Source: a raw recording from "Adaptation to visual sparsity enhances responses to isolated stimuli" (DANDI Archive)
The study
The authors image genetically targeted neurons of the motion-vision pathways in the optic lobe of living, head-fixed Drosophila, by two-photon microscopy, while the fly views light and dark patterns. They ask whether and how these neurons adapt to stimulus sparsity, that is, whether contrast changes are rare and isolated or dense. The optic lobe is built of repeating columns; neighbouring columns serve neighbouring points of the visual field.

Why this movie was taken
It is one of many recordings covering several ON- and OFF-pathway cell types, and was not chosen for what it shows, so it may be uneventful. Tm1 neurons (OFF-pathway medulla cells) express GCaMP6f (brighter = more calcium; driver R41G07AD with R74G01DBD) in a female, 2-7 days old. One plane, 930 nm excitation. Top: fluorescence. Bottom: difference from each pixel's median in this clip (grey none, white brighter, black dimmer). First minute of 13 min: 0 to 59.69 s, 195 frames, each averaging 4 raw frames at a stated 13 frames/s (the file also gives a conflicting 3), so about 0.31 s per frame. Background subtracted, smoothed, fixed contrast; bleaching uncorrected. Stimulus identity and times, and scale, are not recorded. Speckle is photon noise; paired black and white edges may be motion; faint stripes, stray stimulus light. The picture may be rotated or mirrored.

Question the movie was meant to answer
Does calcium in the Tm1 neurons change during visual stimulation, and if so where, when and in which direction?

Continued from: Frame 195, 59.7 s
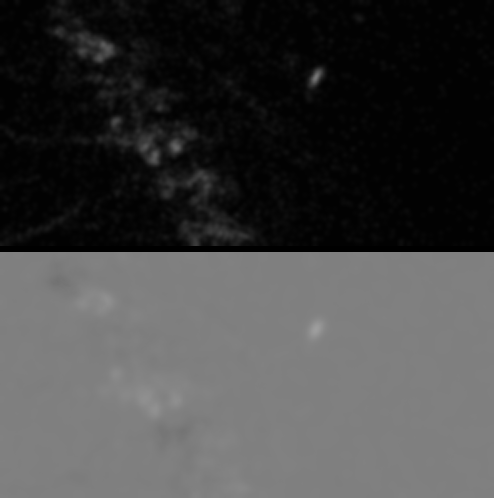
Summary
Tm1 neurons are columnar OFF-pathway cells. From other work, each depolarises when its point in visual space darkens, largely through L2, and passes this signal to T5. GCaMP6f reports the calcium that enters. Here calcium rose and fell in separate arbor clusters along one row, probably neighbouring columns. From about 4.6 to 18 s nearly the whole row fired seven times, 2 s apart, with the outermost end arbors and fourth cluster leading the second cluster and far end by about 0.2–0.4 s on average. It then stopped, apart from one brief response at 21.8 s.

Four ordered sweeps followed. Calcium travelled from the end group to the far end at 26.6–27.5 s and 55.9–56.7 s, and the opposite way at 38.1–39.2 s and 45.1–46.0 s. Each crossing took about 0.8–1.1 s, as expected of moving dark edges, and calcium then fell by half within about 0.3–0.6 s in most arbors. Small local responses returned between sweeps and at the end, suggesting patchy darkening. Reversible order fits Tm1 reporting local darkening, with direction selectivity arising downstream in T5 (PMC6917495), but the visual cause is inferred.

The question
Partly answered. Calcium clearly changes, as brief increases from a low baseline, in the clustered arbors, the isolated patch and some neurites. At 26.8 s the end arbors and patch are high while other columns are quiet; at 38.8 s the middle and far columns are high while the end group is low; at 46.5 s the end group and patch are high as the others decay. No clear decrease appears: values below median match the level of quiet stretches, because activity raised the median. Other work likewise found OFF but not ON bar responses in Tm1 (PMC8371135). The tissue shifts slightly, but ordered several-fold rises are not motion. Without stimulus times, the movie cannot prove visual drive, give latencies or test adaptation to sparsity. The end arbors' peaks barely change across the seven cycles, and the later sweeps show no obvious weakening in the row. All times assume the stated 13 frames/s.

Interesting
1. The sweeps form two mirror-image pairs. The arbors and neurites rose at 38–39 s in almost exactly the reverse of their order at 27 s, and at 56 s in the reverse of 45–46 s, but the two pairs agree only roughly with each other. Probably dark edges moved along two axes, both ways on each. Confidence is fairly high for the mirror order and moderate for the cause; stimulus records would settle it.

2. The isolated patch rose with the outermost end arbors at 26.8 and 39.4 s, lagged them by about 0.3 s at 46 s and led by about 0.4 s at 55.7 s. It probably views a point displaced from theirs along the second axis only. Confidence is moderate; mapping receptive fields with small dark spots, at a faster frame rate, would test this.

3. Spots within one cluster, and the two arms of the branched neurite, peaked at different times, and some changed order between sweeps. Each probably contains more than one cell, so averaging a cluster could blur responses. Confidence is moderate; sparse labelling with volumetric imaging would separate cells from compartments of one cell.

